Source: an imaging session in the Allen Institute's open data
# Visual cortex reports a still image for minutes, then carries its afterimage

The mouse in this session could not stop licking. Its task withheld the next picture until it paused, so the same motionless stripes stayed on the screen for up to two and a half minutes. By accident, the animal ran an experiment on what primary visual cortex (V1) does when nothing changes.

V1 kept reporting the stripes for as long as they stayed. When they finally went, the cells tuned to their photographic negative became more active, and the circuit carried an afterimage for about half a minute. On top of both signals, most of the population surged every two to three seconds, in time with the mouse's fruitless licks.

## The circuit and the experiment

V1 receives the retina's output through the thalamus. Many of its neurons prefer edges of one orientation. Some, classically called simple cells, also care where the light and dark parts fall, while complex cells do not. Layer 1, at the surface, contains a sparse set of inhibitory neurons. Layers 2 and 3 below it are mostly excitatory and send results on to other cortical areas.

The mouse was a four-month-old male with a calcium indicator, jGCaMP8s, concentrated in the cell bodies of both excitatory and inhibitory neurons. Two-photon imaging followed 1,712 cell bodies for an hour, about 9.5 times a second. They lay in eight planes, each 400 µm wide, from 40 to 320 µm deep. Activity is given as percent change in fluorescence, or in units of a cell's own standard deviation (SD).

This was an early stage of training in change detection (Groblewski and colleagues, 2020; PMC7324787). A static black-and-white grating fills the screen, and a lick just after it turns by 90 degrees earns water. There were four gratings, called here vertical A and B and horizontal A and B from their logged angles. The pictures were not available, but the published design implies that B is the negative of A, with black and white exchanged.

The mouse typically gave a double lick every 2.6 seconds and so aborted 1,193 of 1,306 trials. Only 102 changes occurred, and 21 gratings lasted over a minute. It licked within 0.6 seconds of 90% of the changes, where its own rhythm predicts 49%. So it noticed them, but it also guessed, licking as promptly on 7 of 11 sham trials with no change. Its pauses lengthened from 2.4 seconds early in the hour to 3.4 seconds at the end, through learning or fading thirst. It ran for 9% of the time and otherwise sat.

## A still image keeps its cells active

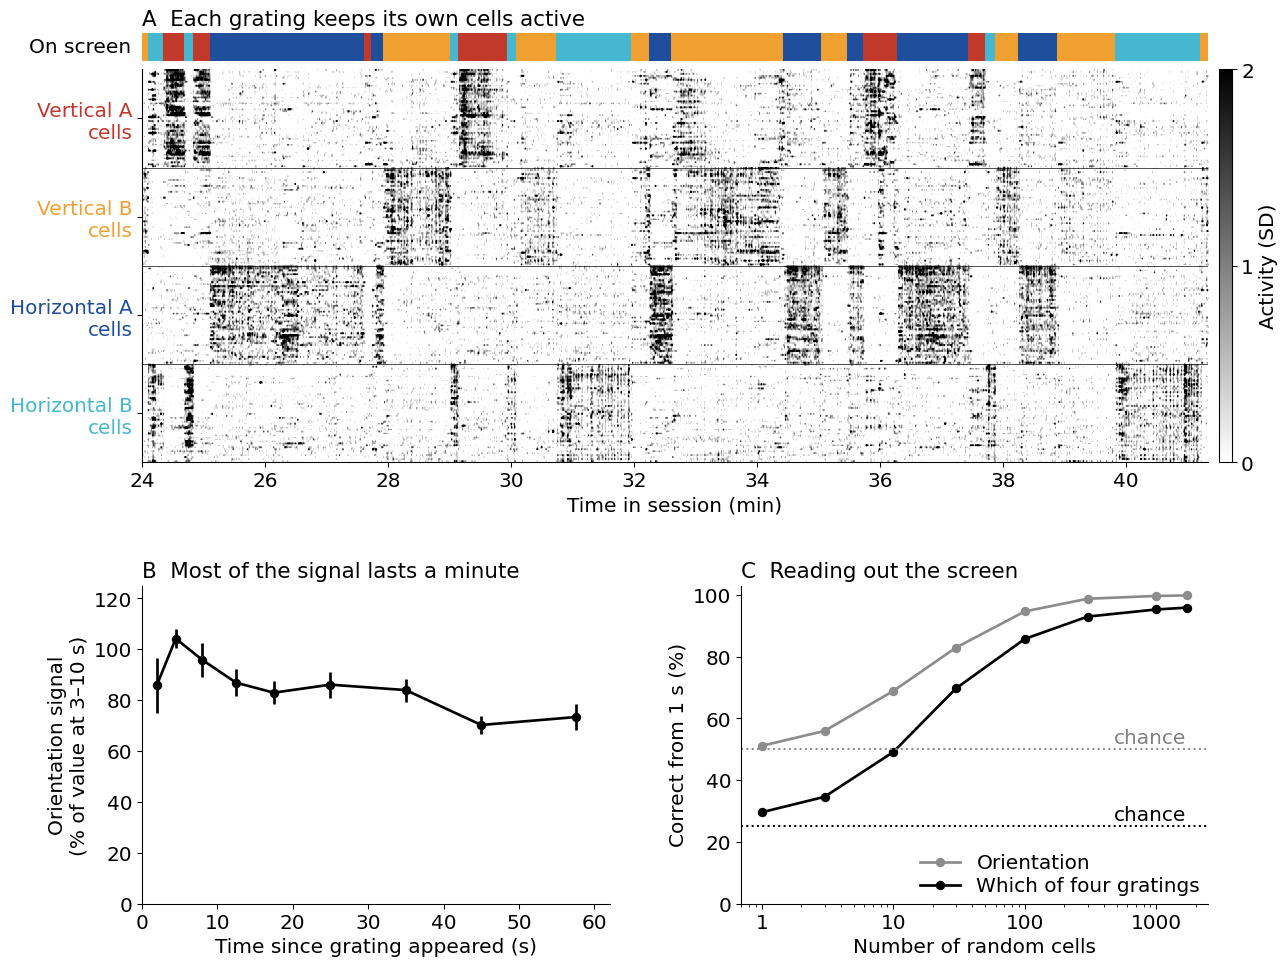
*A: Fifty strongly selective cells per grating, chosen from other parts of the session. B: The orientation signal during the 21 longest gratings, while the mouse sat. C: Accuracy on presentations not used to train the readout. Bars and bands in the figures are standard errors.*

Even with the first three seconds of each grating set aside, 74% of cells distinguished among the four, against 1% with shuffled labels. The share rose with depth, from 37% at 40 µm and 48% at 85 µm to 80–90% between 205 and 320 µm. It was 70% when only sitting periods counted, and 66% after full subtraction of the glow from surrounding tissue, the neuropil.

These cells adapted only partly. After about a minute, the population's orientation signal retained 73% of its strength at 3–10 seconds (95% interval, 65–83%). One second of activity identified the grating 96% of the time. Beyond the first minute of a grating it still did so about nine times in ten, and gave the orientation 99% of the time.

In people, a steadily fixated pattern tends to fade, and small eye movements are thought to restore it (PMC4411984). This mouse's eyes were free to move, so the lasting signal need not be a cortical memory. More probably the thalamus keeps driving these cells, helped by small shifts of the image on the retina.

## The cells report where the stripes are

A grating and its negative have the same orientation, yet V1 treated them as different pictures. Their activity patterns lay 93% as far apart as those of perpendicular gratings. Of the 1,269 selective cells, 70% responded differently to their best grating and its negative. Horizontal A was the favourite of 37%, and each of the others of about 21%. Cells with opposite preferences were intermingled, with almost no local clustering.

This is how simple cells should behave: a bright bar on one part of the receptive field excites the cell, and a dark bar in the same place does not. Cells that prefer plain light or dark in one spot could contribute too, and four gratings cannot separate the two kinds.

A minority of cells carried the picture especially well. Ten random cells named the grating from one second of activity 49% of the time, where chance is 25%. Thirty reached 70%, a hundred 86% and three hundred 93%. Four well-chosen cells, one per grating, also reached 86% on presentations that played no part in choosing them.

Preferences were fairly stable. Of 605 cells selective in the first half hour, 74% had the same favourite in the second, below the 86% for random halves of the session. But gratings were held much longer early on. When only the same 2–10 seconds of each grating were compared, the figures were 84% and 87%, so much of the apparent drift probably reflects viewing time. A readout trained on the first half hour was 97% correct on the second.

## A vanished grating leaves its negative behind

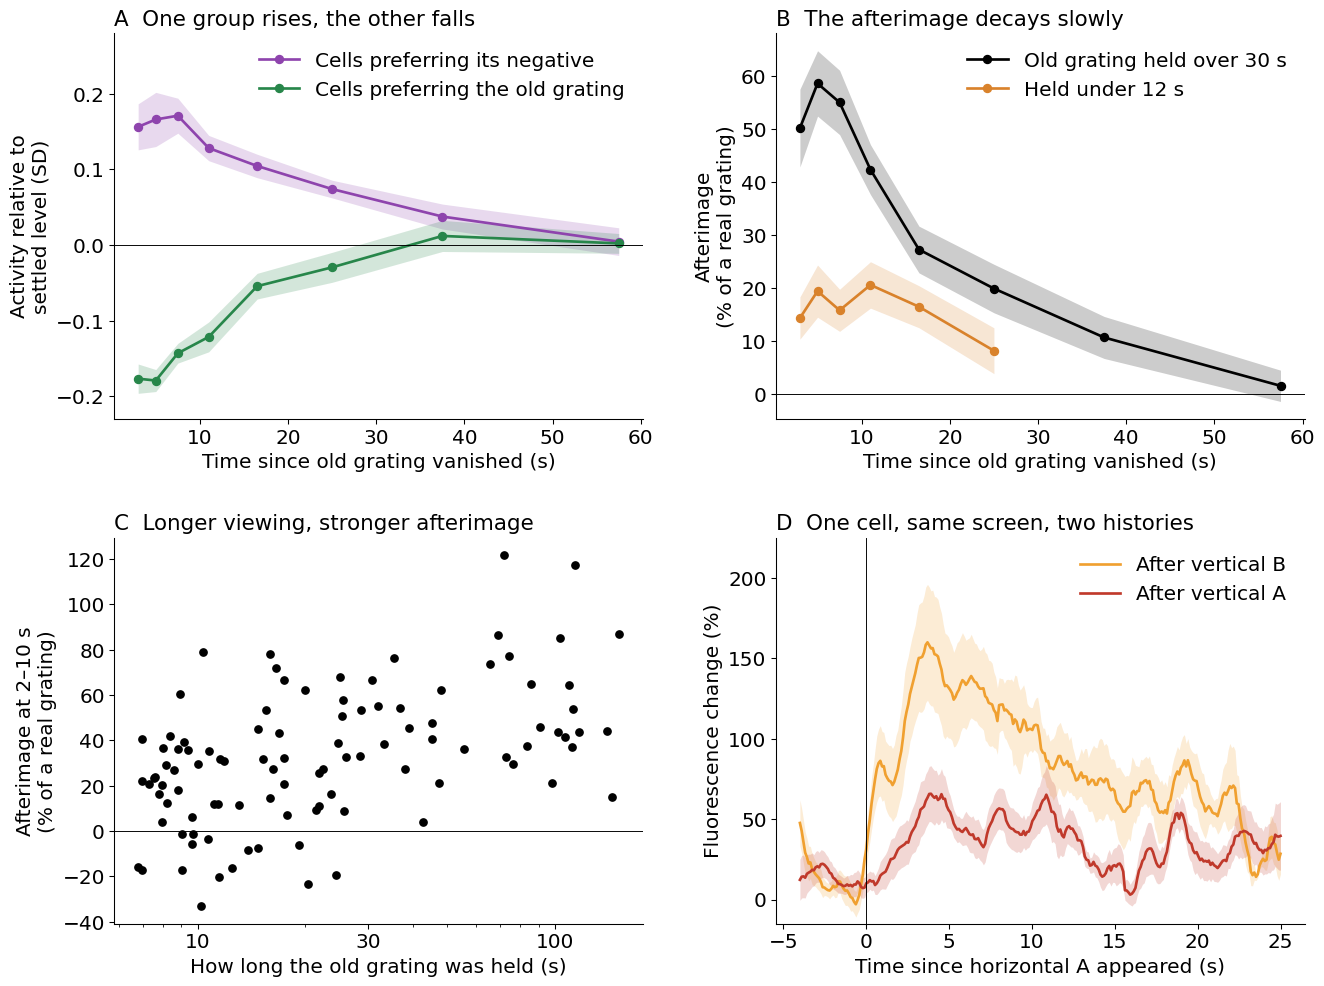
*A: Two groups of cells after a grating held over 30 seconds gives way to a perpendicular one. B, C: Size of the afterimage, with one dot per change in C. D: A strongly history-dependent cell, 320 µm deep.*

Every change swapped vertical for horizontal or the reverse, so the new grating had no reason to favour either version of the old orientation. The circuit favoured one anyway. After horizontal A disappeared, the horizontal B cells gained activity, although the screen now showed vertical stripes. The same happened after vertical gratings.

Between 2 and 10 seconds after a change, the population leaned toward the old grating's negative in 87 of 102 cases. It did so in all 34 cases where the old grating had stayed over 30 seconds. None of 2,000 shuffles of the stimulus history came close to the average effect.

The lean was large. Let 100% be the distance by which a real grating moves the population from the midpoint between itself and its negative. Gratings held under 12 seconds left an afterimage of 17%, and those held over 30 seconds left one of 53%. The dependence on viewing time survived allowance for time in the session (rank correlation 0.47). The afterimage decayed with a time constant of about 18 seconds (95% interval, 14–24). The population revealed which of the two possible gratings had come before on 91% of changes at 2–6 seconds and 85% at 10–20 seconds. A lean of about 10% remained at 30–45 seconds, and none after a minute.

The effect had two sides. After long gratings the recently active cells fell 0.16 SD below the level at which they later settled, as fatigue would predict. But the cells most strongly preferring the negative rose above their settled level by 0.15 SD. Lingering calcium would push both the other way. The afterimage was similar on trials without running, and measured 42% in fluorescence with no correction for a moving baseline.

The likeliest source is local adaptation early in the visual pathway. Retina that has lain under a white bar becomes less sensitive, retina under a black bar more so, and the next picture arrives with the old one subtracted. Retinal ganglion cells are known to give rebound responses that could carry afterimages (Zaidi and colleagues, 2012), while human experiments argue that cortex contributes as well (Dong and colleagues, 2017; PMC5253736). Fatigued cortical cells could, for instance, release their opposites from inhibition. This session cannot locate the source, exclude a ghost on the monitor itself, or show that the mouse perceived anything.

One result fits simple subtraction poorly. After its first seconds the pattern lost only about a quarter of its strength, yet it left an afterimage of about a half. A guess is that cortical responses saturate at high contrast, which would hide the weakening of a strong image and magnify a faint one.

## Vertical stripes sometimes flip with no change on the screen

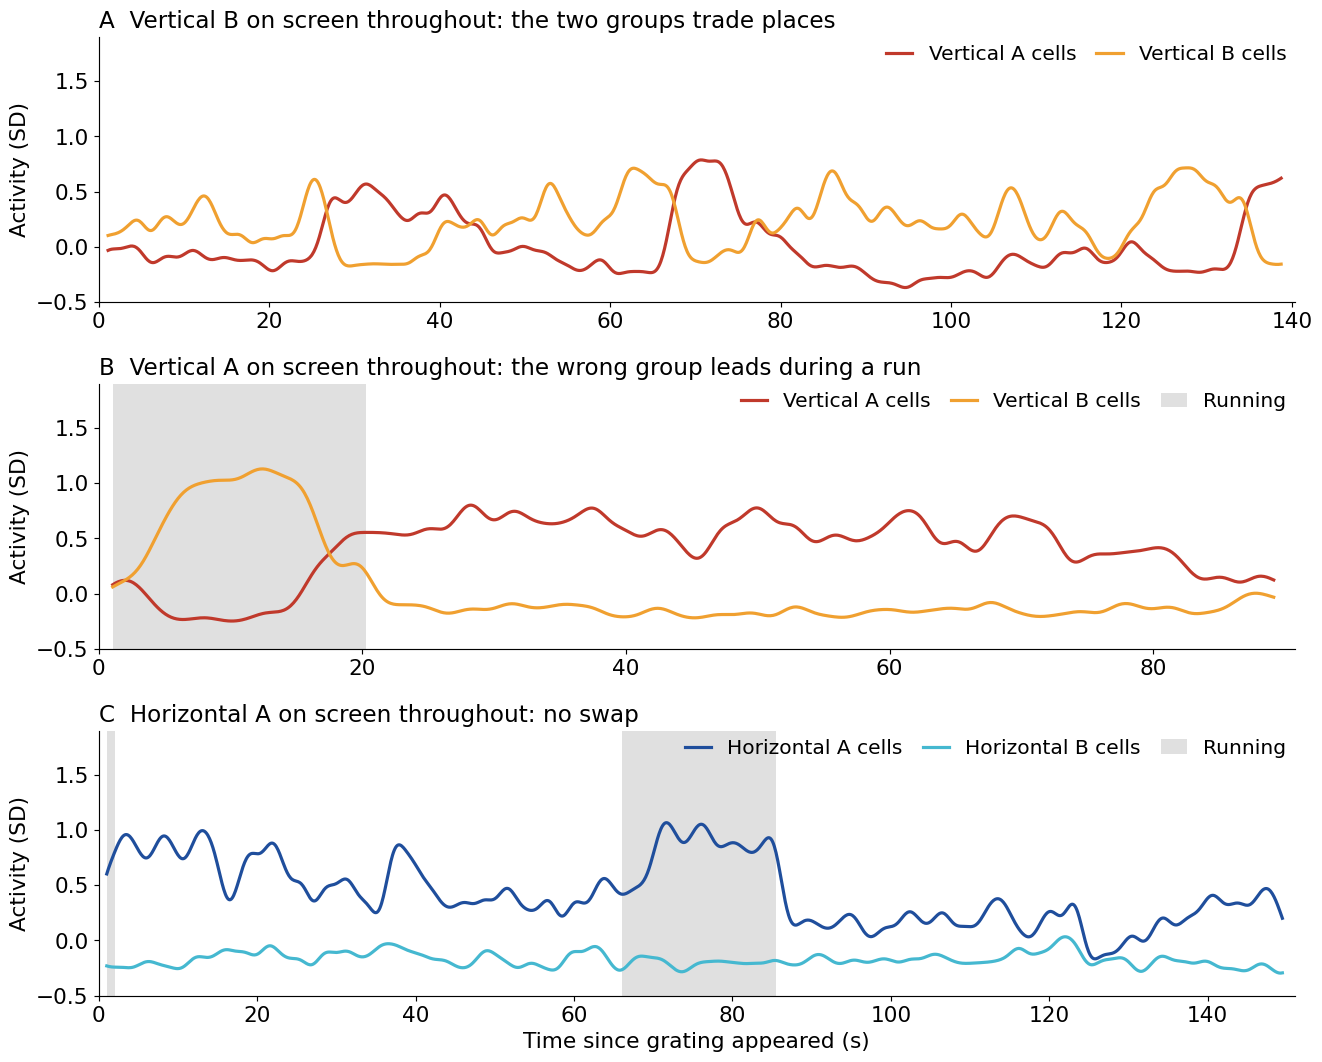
*Fifty cells per group during three single presentations. A and B were chosen to show swaps. C is the longest grating of the session.*

Now and then, during an unchanging vertical grating, its usual cells fell quiet and the cells for its negative took over. Depending on the readout, the population signalled the negative in 7–10% of the seconds spent on vertical gratings, against about 1% for horizontal ones. Unbroken reversals of five seconds or more occurred in six vertical presentations and no horizontal one. The longest crept in gradually and lasted about half a minute.

Three presentations supplied about 70% of the reversed vertical seconds. A few reversals coincided with runs, but about four fifths of the reversed time came while the mouse sat. Orientation itself was almost never mistaken: across the session it was right in 99.8% of seconds.

Gaze is the natural suspect. Rapid eye movements in head-fixed mice are strongly confined to the horizontal axis (Zahler and colleagues, 2021; PMC8747496). A sideways shift of one stripe's width turns a vertical grating into its negative on the retina and leaves a horizontal grating as it was. No eye record was available, so this remains an inference from a handful of episodes. If it is right, the cells were reporting the retinal image correctly throughout.

## Most cells rise with an unrewarded lick

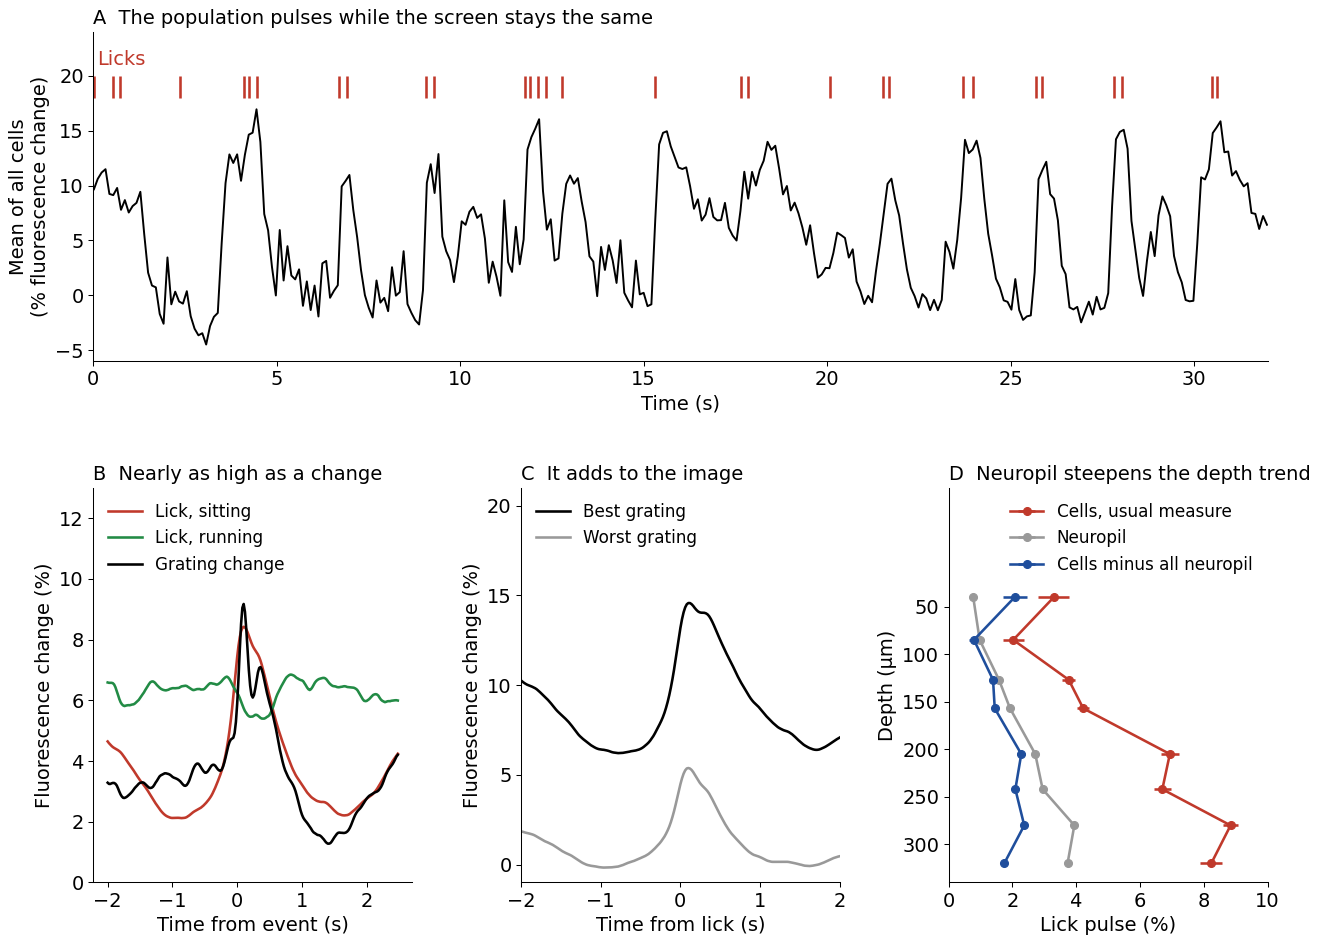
*A: Half a minute with clear pulses. B: Population averages around licks and grating changes. C: Selective cells during licks, with their best or worst grating on the screen. D: Pulse size by depth; grey and blue are percentages of a cell's total brightness, glow included.*

Across about 790 bouts of licking made while the mouse sat before an unchanging screen, 96% of cells reliably brightened. The neuropil pulsed too and inflates that share. With it fully subtracted, 70% of cells still rose and under 2% fell. Mean fluorescence climbed from 2.3% to 8.5% above baseline, nearly the 9.1% peak that followed a rotation of the entire screen. The rise was a quarter complete 0.24 seconds before the tongue touched the spout. It peaked about 0.1 seconds after contact and had halved by about 0.6 seconds. Ten random cells told a lick from the preceding lull 75% of the time, and a hundred did so 85% of the time, where chance is 50%.

The pulse grew from 2% at 85 µm to nearly 9% at 280 µm, but the neuropil's pulse grew as steeply. Without the neuropil, only the 85 µm plane stood out as weak. The other seven differed less than twofold, and layer 1 matched the deep planes. Movement of the brain under the microscope is an unlikely cause of the pulse, since it should dim many cells as it brightens others.

The pulse also strengthened the picture. Selective cells gained 7.8 percentage points when their best grating was showing and 4.5 with their worst, which widened the gap between the two by about 40%. A shared excitatory drive would do this if cells already near or above threshold turn it into more spikes. The picture did not depend on the pulses, because the gap stayed open in the lulls.

## The pulse looks like a change of state

Three observations argue against a signal for tongue movement as such. While the mouse drank its reward, licking nearly five times a second, mean activity sank to 2.0%, half its sitting average. While it ran, activity stayed near 6–7% and lick bouts added no pulse. And small fidgets of the running wheel predicted the sitting population's mean activity somewhat better than licks did, explaining 25% of its variance against 19%. Wheel movement was not required either: the pulse was intact in 86 bouts with the wheel almost still.

Between licks, the population often broke into a shared flutter at 3–4 cycles per second, near the limit this imaging can follow. It weakened during each pulse. Its power was about four times greater in sitting than in running, though slower fluctuations differed similarly. Bouts of a rhythm near 5 Hz are known in the visual cortex of awake mice (PMC12894671), as is movement-related activity across much of the brain (Wang and colleagues, 2025; PMC12779545).

The probable picture is a cortex that slips into an idling state within a second of each attempt and is roused as the next begins. Running would hold it in the roused state, leaving a lick nothing to add. Input from motor areas, the thalamus or cholinergic fibres could do the rousing, and eye movements or blinks might contribute. None of these was measured.

A real change recruited the circuit differently. Its response peaked about 0.1 seconds after the grating turned, well before the typical lick at 0.37 seconds. Averaged over gratings, it reliably raised about a third of cells: half of those at 205–242 µm, but a fifth or fewer in the two shallowest planes. A cell's response to changes said almost nothing about its lick pulse (correlation 0.01). Because the two peaks are so alike in height, total activity is a poor guide to whether the screen has changed, and a downstream area would need to know which cells fired.

## Four unusual cells

These are extremes picked from 1,712, so their numbers are probably flattering.

One neuron at 127 µm behaved almost like a switch. It averaged 187% above baseline during horizontal A and 10–23% during the other gratings, and still averaged 149% after the first minute. Its activity separated all 24 presentations of that grating from the other 79 without error.

A layer 1 neuron at 40 µm, inhibitory to judge by its position, did what most cells did not: it ignored stripe position. It held the same raised level for both horizontal gratings. The step was under 5%, yet it separated horizontal from vertical presentations almost perfectly, while the surrounding neuropil moved by less than 1%. Of the 16 selective cells in that plane, 14 preferred horizontal, against 58% of selective cells overall. Thirteen ranked the two versions of one orientation first and second, against 42% overall. Pooling many simple-cell inputs of one orientation would produce this, though the sample is small.

A neuron at 320 µm responded mainly to a sequence. Horizontal A drove it to 129% when it followed vertical B, to 46% when it followed vertical A, and to only 20% once it had been up for half a minute. The cell may prefer the checked pattern formed when real stripes cross an afterimage. In all, at least 12% of cells depended strongly on the previous grating, against 0.1% with shuffled histories.

Finally, a neuron at 85 µm ran against the crowd. It was the most reliably suppressed of the few cells that dipped with licks, and it also fell by almost one SD during running. It may receive inhibition that movement recruits, but its type is unknown.

## What this session adds

This is one patch of V1 in one mouse on one day, and it cannot show what training changed. It does show three influences in the same population. The image present now explained about 5% of an average cell's moment-to-moment variance, and the animal's licking and running about 3%. The negative of the previous image, strong only after long holds, explained about 0.4% over the hour. At this stage of training, the mouse has a hand in all three. Its impatience determines how long each picture stays, and so how strong an afterimage lies over the next one it is asked to detect.

